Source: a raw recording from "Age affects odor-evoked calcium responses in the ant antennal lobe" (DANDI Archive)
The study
The authors image odour-evoked calcium in the antennal lobe of living clonal raider ants (Ooceraea biroi), about two weeks or two months old, to ask whether odour coding differs between these ages. Ants receive general odorants, alarm pheromones or paraffin oil solvent.

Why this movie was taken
It is one of many recordings, not chosen for its content. An 18-day-old worker receives 48% ethanol, triggered from 2.4 to 7.4 s. GCaMP6s (ObirOrco-QF2, 15xQUAS-GCaMP6s; ie1-DsRed also inserted) reports calcium in Orco-positive olfactory sensory axons in the glomeruli. Two-photon, right antennal lobe; up is lateral, right anterior, though the picture may be rotated or mirrored. Top row: mean of 4 planes 25-70 µm deep; bottom: 4 planes 85-130 µm; other glomeruli are missed. Left: fluorescence, contrast set separately for each row. Right: dF/F against the first 3 volumes (dark grey none, brighter a rise, black -25% or lower). 40 volumes, 1.21 s apart, 0 to 47.18 s; 0.385 µm per pixel. Planes are aligned in x and y only: depth motion can cause flicker or lobe-wide mottling, and bleaching slow dimming.

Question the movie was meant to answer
Does fluorescence in the antennal lobe change around the ethanol stimulus, and if so where, when and in which direction, as distinct from motion or bleaching?

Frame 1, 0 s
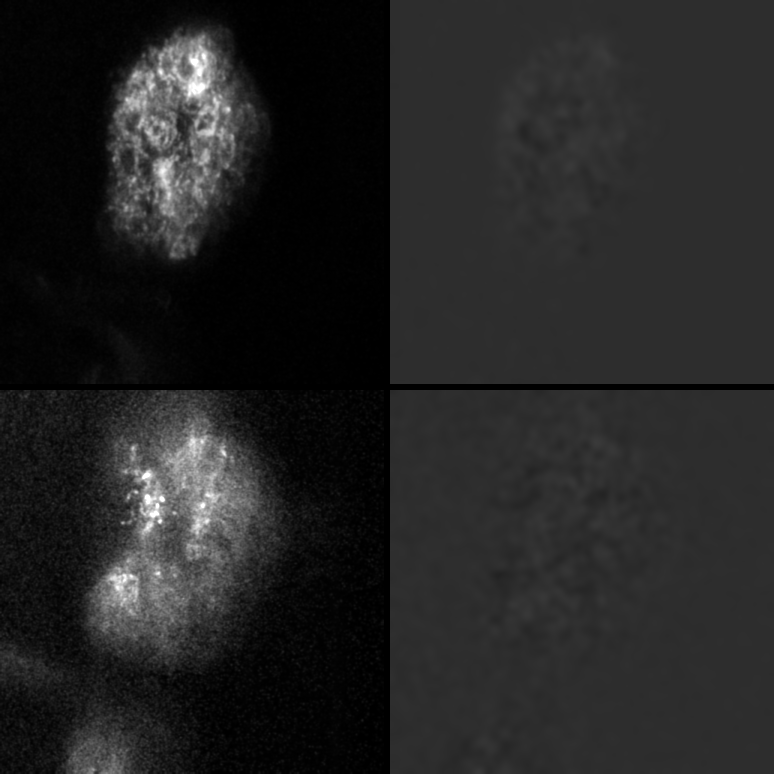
The axon terminals of the ant's olfactory sensory neurons fill this antennal lobe and are at rest, about 2.4 s before ethanol is triggered. Each neuron's cell body sits in the antenna, where an odorant receptor paired with Orco forms an odour-gated cation channel. In insects generally, neurons sharing a receptor converge on one or a few glomeruli, so an odour's identity is carried by which glomeruli are active. Spikes reaching the terminals open voltage-gated calcium channels, calcium drives transmitter release onto projection and local neurons, and GCaMP6s brightens, reporting this input but not the lobe's output.

Resting GCaMP6s already outlines the anatomy. In the superficial planes, labelled axons form packed rings around darker cores, consistent with the hymenopteran pattern of sensory axons ending mainly in the glomerular rim. The deeper planes hold bright punctate clusters, probably axon bundles or terminals, within haze that likely reflects light scatter. Brightness here reflects indicator abundance as well as calcium, so bright glomeruli are not necessarily active.

The dF/F maps show only faint mottling, but this volume belongs to its own baseline, so flatness is largely expected. The test is whether ethanol recruits particular glomeruli, raises or lowers their calcium, and how quickly they recover.

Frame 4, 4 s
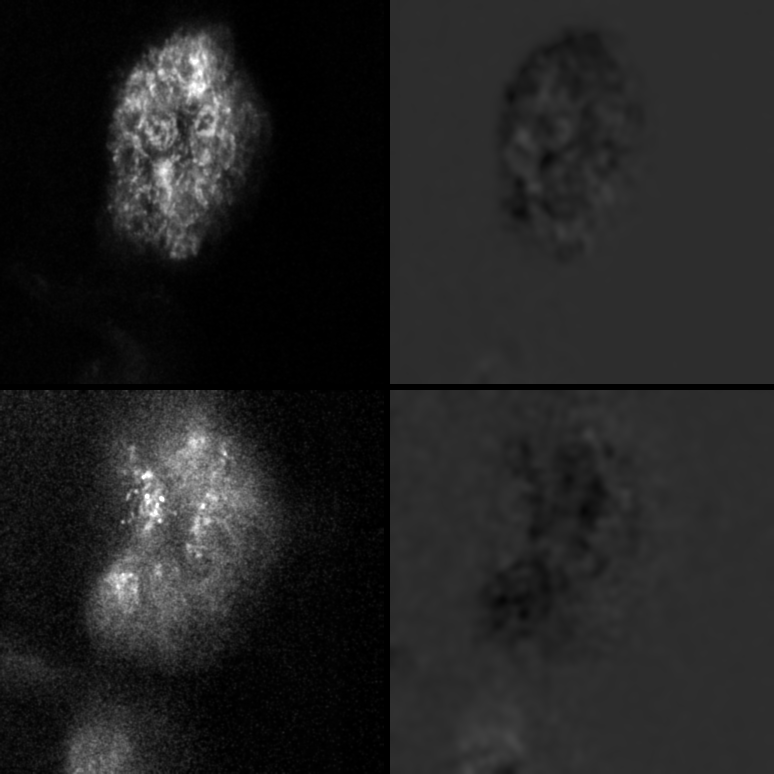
About 1.2 s after the ethanol trigger, sensory axons across the lobe give less GCaMP6s signal, and no glomerulus is clearly recruited. The first three volumes stayed nearly flat, then dF/F dropped within one volume. The loss is patchy throughout the superficial lobe and strongest in the deeper planes, in a protruding posterior group of terminals and an elongated band farther anterior, each about 10% or more below baseline. Bleaching would not produce so abrupt and uneven a step.

One possibility is that ethanol reduces spontaneous firing: in flies, some odorants inhibit receptor neurons below their basal rate (PMC5676773), and less spiking would let terminals clear calcium. The lobe may equally have shifted in depth, perhaps jolted by odour delivery or the ant moving. Superficial rings and deep puncta keep nearly the same arrangement, so any shift is still small, but a labelled structure outside the lobe shows a rise beside a dark edge, which favours at least some movement. Whether the loss settles onto fixed glomeruli and recovers after ethanol ends should help separate these.

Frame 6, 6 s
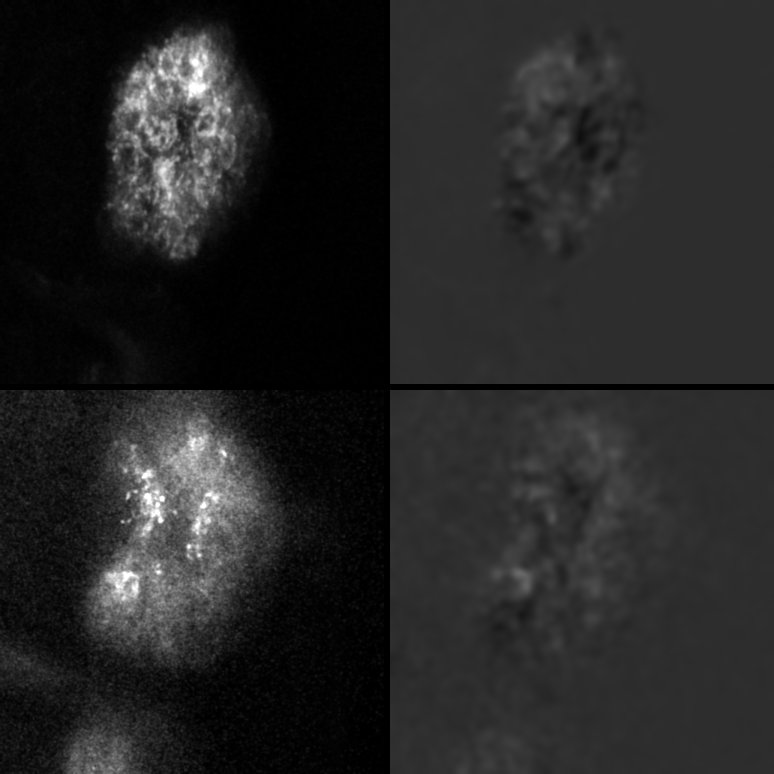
The sensory terminals lose and regain GCaMP6s signal within about two volumes while ethanol is still on, so most of the earlier loss is better explained by tissue movement than by sustained inhibition. The superficial loss first deepened sharply, reaching at least 25% in patches and most completely at the lateral end, then largely disappeared by 6 s. For axons with many different receptors to fall silent and refill with calcium together is possible but unlikely, especially as GCaMP6s generally dims slowly when calcium falls. The superficial rings altered at 5 s regain nearly their original form, deep puncta sharpen again, and the structure outside the lobe begins to lose its rise, as if the original depth were returning.

The recovery overshoots in places. The lateral end now stands about 7% above baseline, and the deep axons are also raised on average, most visibly anteriorly, while losses remain in a central-to-anterior superficial patch and near the posteromedial edge. In the protruding deep posterior group, terminals show a small rise directly beside a loss. The overshoot could be ethanol-driven calcium entry that the movement had hidden, although a rise paired with a loss also fits a slight displacement, so a response is not yet established.

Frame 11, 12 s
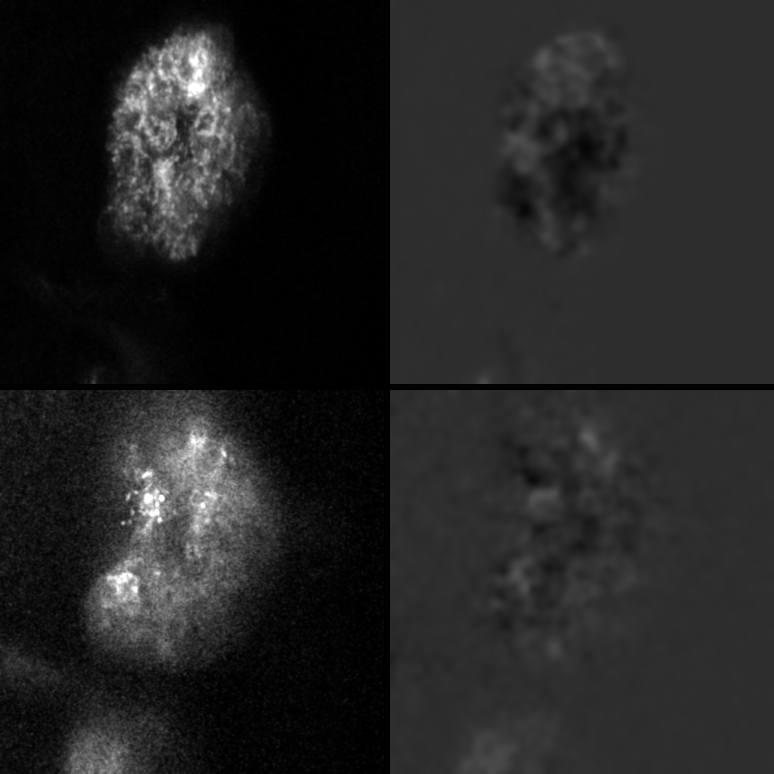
The sensory axons at the lateral end of the superficial lobe and through much of the deeper lobe show a transient rise around the end of ethanol, the best candidate here for odour-evoked calcium entry. The lateral signal reaches about 15% above baseline at 7 to 8 s, then falls to about 7% by 12 s. Over the same volumes the protruding deep posterior terminals form a rounded rise of about 13%, and deep axons anterior to them rise as much before fading. Superficial rings stay almost unchanged meanwhile, and the gradual fall after odour fits calcium clearance and GCaMP6s decay. A shift opposite to the one at 5 s could also brighten the lateral end, so excitation is plausible rather than proven.

Slow drift probably acts as well. Superficial loss deepens across the central and medial lobe and keeps growing after ethanol ends at 7.4 s, so it does not look like inhibition that tracks odour, although delayed suppression of firing cannot be excluded. Some posterolateral puncta fade beside a new rise, and the protruding posterior group breaks into rises and losses by 12 s. The structure outside the lobe brightens again, peaking near 10 s, but now while the lobe is raised rather than dimmed, so it may hold labelled axons with calcium signals of their own.

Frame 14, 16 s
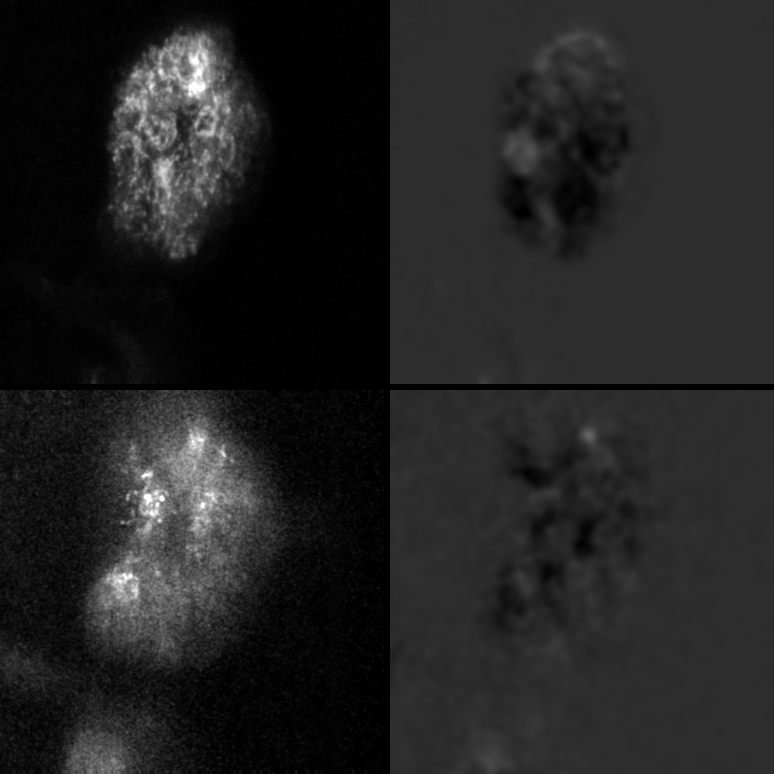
The sensory axons raised around the end of ethanol return to baseline, while unrelated losses spread through the rest of the lobe. The lateral end, about 15% up at 8 s, is only about 3% up at 15 to 16 s, with a thin bright rim left. The protruding deep posterior terminals lose their rise by 13 s and are several percent below baseline by 16 s. Their parallel decay is what calcium clearance would give; the small undershoot needs no suppressed firing, because the lobe as a whole has dimmed by a similar amount, probably through bleaching, drift or both.

The superficial loss deepens medially and anteriorly, reaching about 20% in the medial lobe. It continues well after the odour and is uneven, so slow displacement with some bleaching remains likelier than inhibition.

A compact posterior superficial patch, perhaps one or two glomeruli, instead climbs slowly to about 15% above baseline, and a small lateral deep spot also stays raised. Sustained calcium in a few axons is possible, but neither falls after the ethanol pulse, and drift could bring brighter terminals into the imaged planes.

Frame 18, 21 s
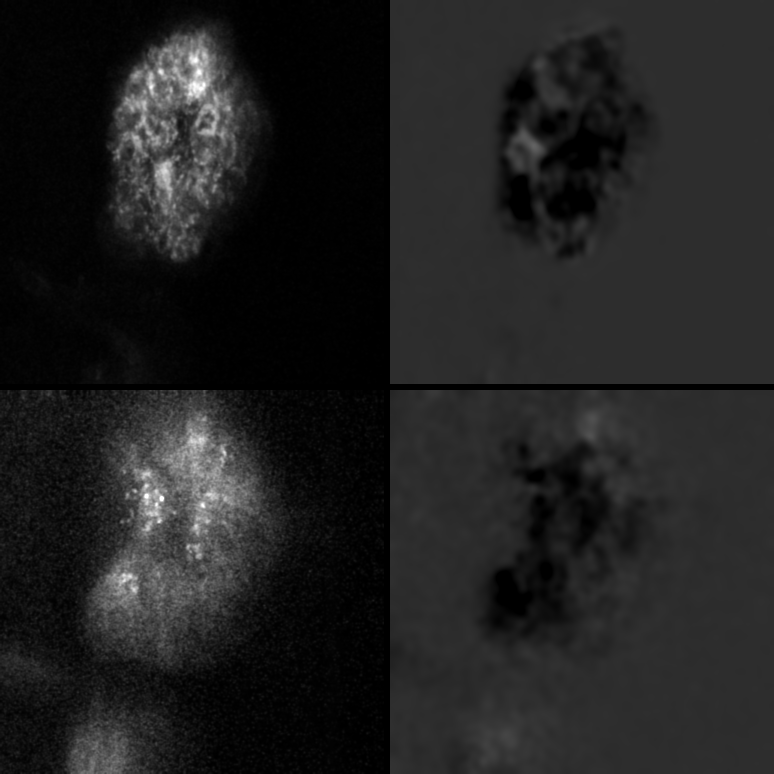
The sensory axons abruptly lose GCaMP6s signal at both depths at 21 s, more than 13 s after ethanol ended, after holding a nearly steady pattern of losses from 16 to 19 s. The superficial loss now includes much of the lateral end, and the protruding deep posterior terminals darken most, together with axons in the centre and anterior band. This resembles the sudden loss at 4 s, so its recurrence without odour strengthens the case that the earlier drop was also movement, probably a brief shift of the brain in depth.

Deep puncta support this: a faint group at the medial end of the anterior band sharpens while the posterolateral cluster is rearranged, as if different parts of the axons had entered the planes. Bleaching would be gradual, and a synchronous fall in firing would not sharpen puncta.

The posterior superficial patch stays above baseline but narrows into an irregular outline. Sustained calcium remains possible there, though its changing shape fits displacement better.

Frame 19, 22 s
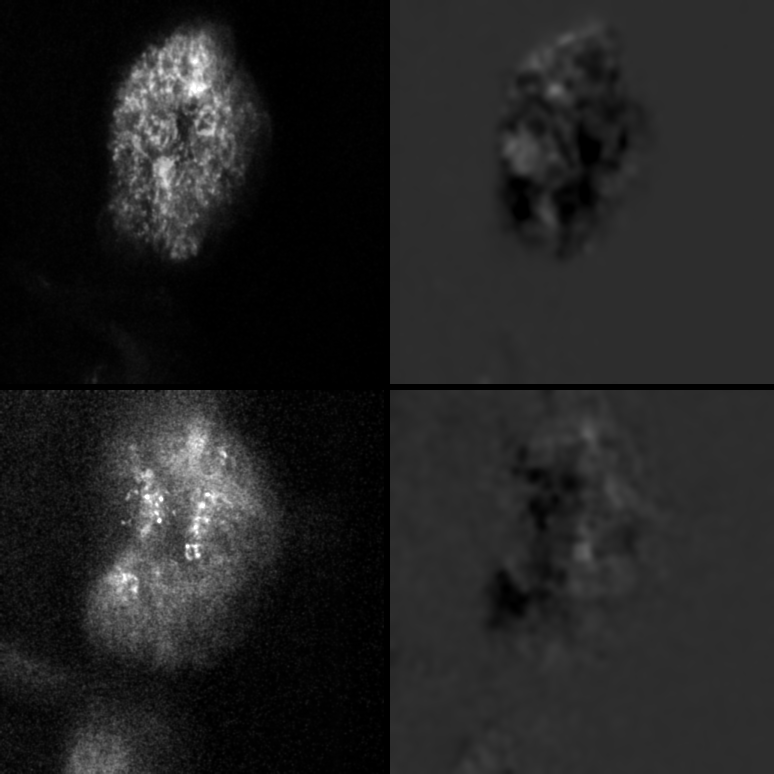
The sensory axons regain much of the GCaMP6s signal lost at 21 s within one volume, so that drop was a brief displacement rather than a lasting silencing of input. The lateral superficial lobe returns to about baseline, anterior deep losses largely clear, and the structure outside the lobe loses most of its rise. This repeats the fall and rebound seen during ethanol, but without the lobe-wide overshoot that followed there, so rebounding alone does not reproduce the rise at 7 to 8 s.

The lobe has probably not returned to its starting position. Superficial glomerular rings look more granular, central and medial losses persist, and the protruding deep posterior terminals remain well below baseline, though over a smaller area. At the medial end of the anterior deep band, sharp puncta now form a compact cluster with a local rise. Calcium entry into those axons is possible, but their changing arrangement suggests different profiles entering the planes.

The posterior superficial patch broadens again into a rounder rise. Its signal therefore follows these shifts at least partly, making sustained calcium harder to infer.

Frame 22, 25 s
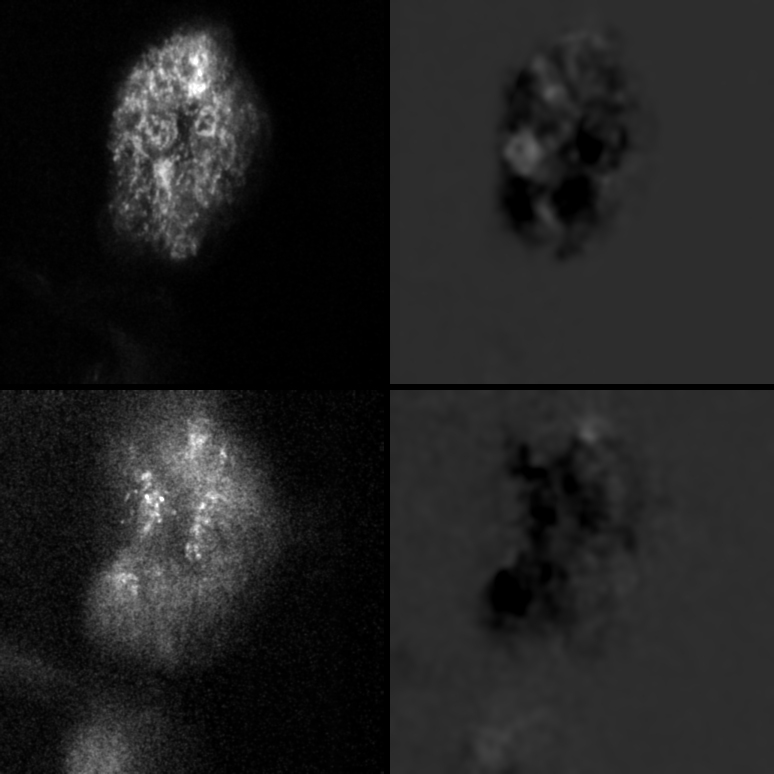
The sensory axons again lose GCaMP6s signal gradually after the 22 s rebound, with no new odour-linked recruitment, as the lobe probably resumes its slow drift. In the deep planes, the rise at the medial end of the anterior band vanishes by 23 s as its compact cluster of puncta breaks up. This favours axon profiles passing briefly through the planes over calcium entry, because GCaMP6s usually decays without rearranging the structure. Losses then spread along that band and widen in the protruding posterior terminals through 25 s.

In the superficial lobe, the central and medial losses consolidate into rounded, glomerulus-sized patches, and the posterolateral margin darkens. Glomerular shape alone does not prove silenced input: neighbouring glomeruli differ in resting brightness, so a depth shift can also produce such patches. The posterior superficial patch remains raised and becomes more compact and ring-like, as expected if one glomerulus's axon-rich rim moved into view, although sustained calcium there is still possible.

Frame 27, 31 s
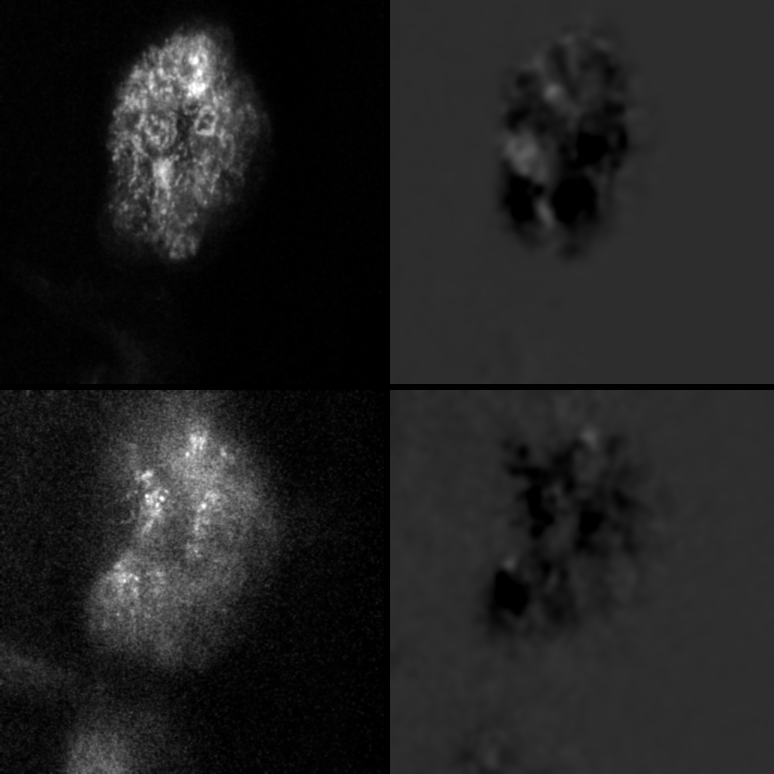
The sensory axons settle into a largely fixed pattern of losses that breathes with small shifts of the lobe, and no glomerulus is newly recruited 18 to 24 s after ethanol ended. At 27 s the deep losses ease just as the superficial lateral and anterior axons lose signal for one volume; these recover by 28 s, and the deep band darkens again by 31 s without any odour cue. Along that band, the medial puncta sharpen again around 27 s, then fade at 31 s as a new loss opens. That return of similar profiles fits terminals moving in and out of the planes, though fluctuating spontaneous calcium cannot be ruled out.

The protruding deep posterior terminals stay strongly below baseline, with a small rise forming along their lateral edge from 27 s, a pairing typical of displacement. The two medial superficial losses stay fixed and glomerulus-sized, so a lasting offset in depth, perhaps with uneven bleaching, probably explains them better than prolonged silencing. The posterior superficial patch remains raised but loses its ring form, without a calcium-like rise and decay.

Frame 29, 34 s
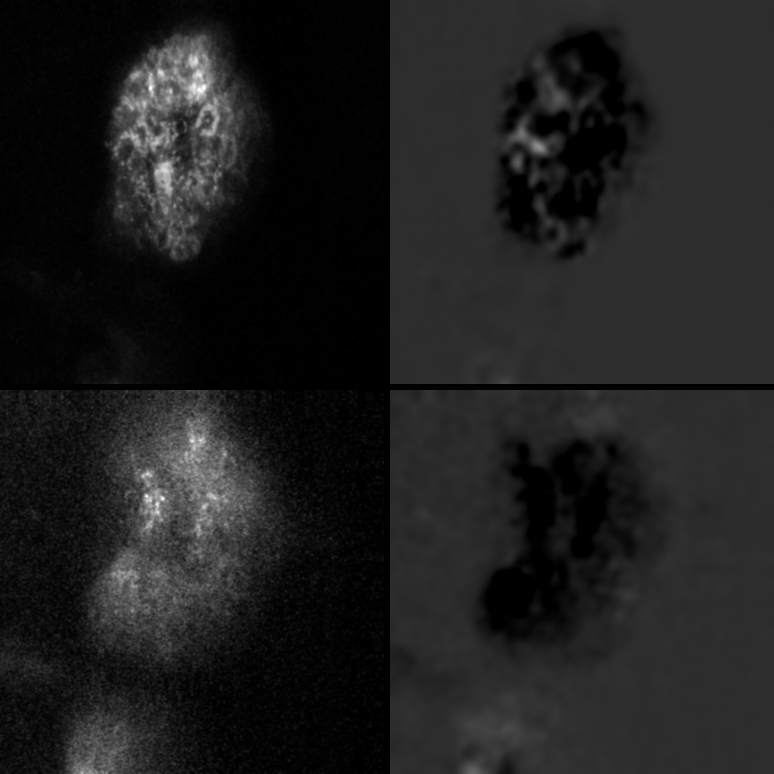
The sensory axons abruptly lose GCaMP6s signal at both depths for a third time, about 26 s after ethanol ended, so the lobe has probably been jolted in depth again. The pattern held almost unchanged from 31 to 33 s, then changed within one volume, faster than GCaMP6s usually dims after calcium falls. The structure outside the lobe again brightens beside a dark edge, matching the drop during ethanol.

The superficial axons give the clearest evidence: a ring-within-a-ring profile in the posterior lobe is replaced by several smaller, sharper rings, and dF/F turns into a mesh of rises around losses. Silenced terminals would dim in place; new rims suggest that different slices through the glomeruli have entered the planes. The posterior superficial patch breaks into this mesh, further weakening it as a site of sustained calcium. In the deep planes, losses fill both rows of puncta and broaden across the protruding posterior terminals, erasing the small rise along their lateral edge.

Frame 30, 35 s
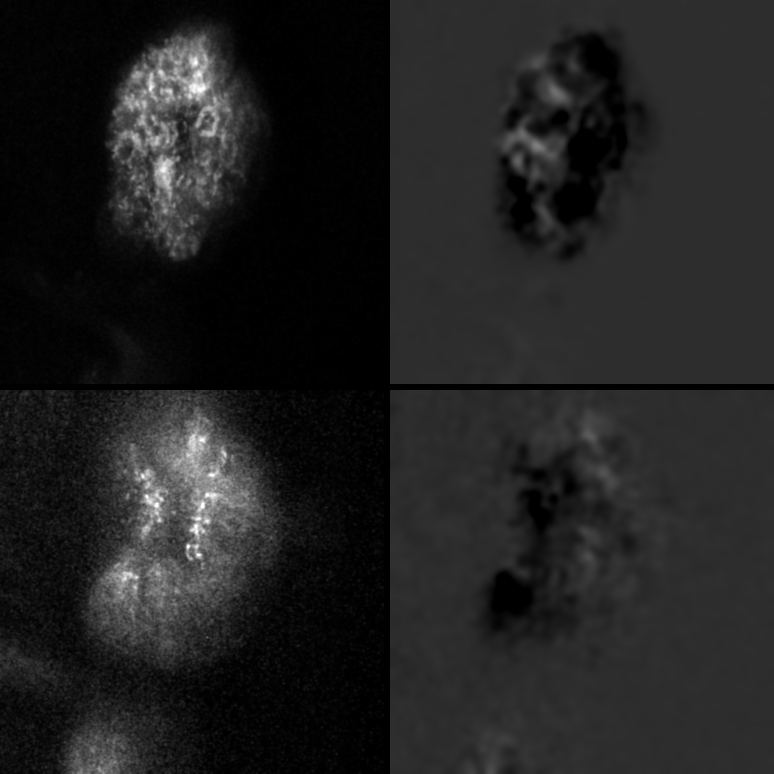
The sensory axons regain most of their deep GCaMP6s signal within one volume, about 28 s after ethanol ended. This third fall and rebound again looks like a brief displacement rather than silenced and then restored input. Along the deep anterior band, the loss nearly vanishes as a chain of puncta sharpens, ending medially in a small ring. Weak rises appear beside the chain and toward the lateral edge. Renewed calcium entry could brighten terminals, but it would not explain the sharper, rearranged profiles as simply as terminals returning to the imaged planes. The structure outside the lobe loses only part of its rise, so the tissue has probably not fully moved back.

Recovery is uneven. The posterior row keeps a patchy loss, and the protruding deep posterior terminals stay strongly below baseline over a smaller area. Superficial axons recover less: the mesh softens, but rings remain displaced and the large central and medial losses persist. If shallow and deep planes are scanned one after the other, a movement ending partway through the volume would leave this mismatch. No glomerulus brightens in a way tied to ethanol here.

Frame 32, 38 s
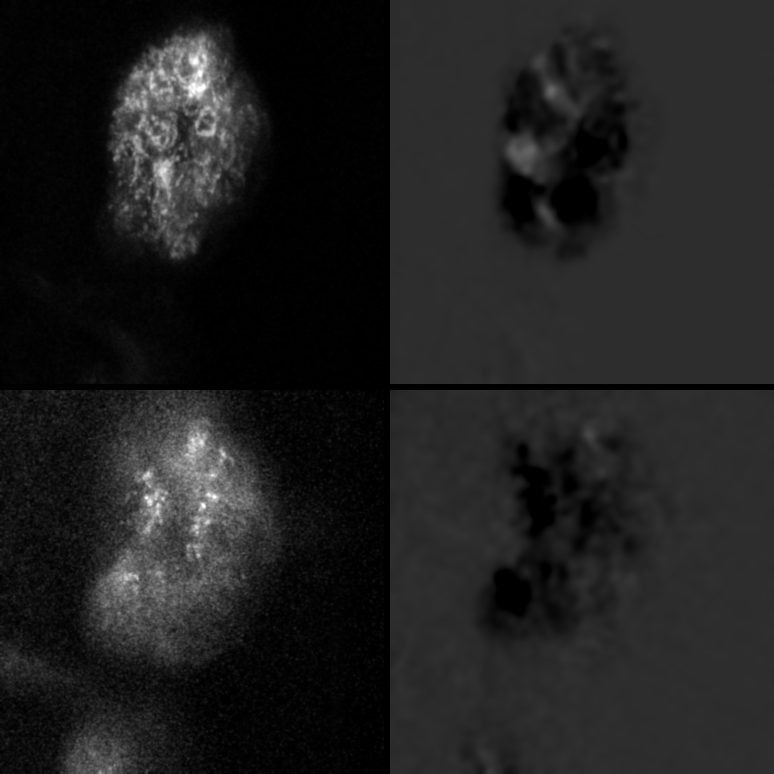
The superficial sensory axons complete their rebound from the third drop by 36 s, one volume after the deep ones, so input there was probably displaced rather than silenced. The mesh of rises and losses clears, lateral losses ease, and the ring-within-a-ring glomerular profile lost at 34 s returns. The neighbouring posterior patch becomes a compact, rounded rise again at the same time. Its repeated break-up and return with these shifts ties it to which axons lie in the planes, although raised calcium cannot be excluded.

The deep axons meanwhile lose signal stepwise through 38 s: the anterior chain and its medial ring fade, the weak rises beside them shrink, and losses deepen along the posterior row. The two depths change in opposite directions only to 36 s; by 38 s superficial axons dim slightly as well. Renewed slow drift or tilt fits this sequence better than a lobe-wide fall in firing. The protruding deep posterior terminals and the central and medial superficial patches stay strongly reduced, consistent with a lasting offset plus possible bleaching.

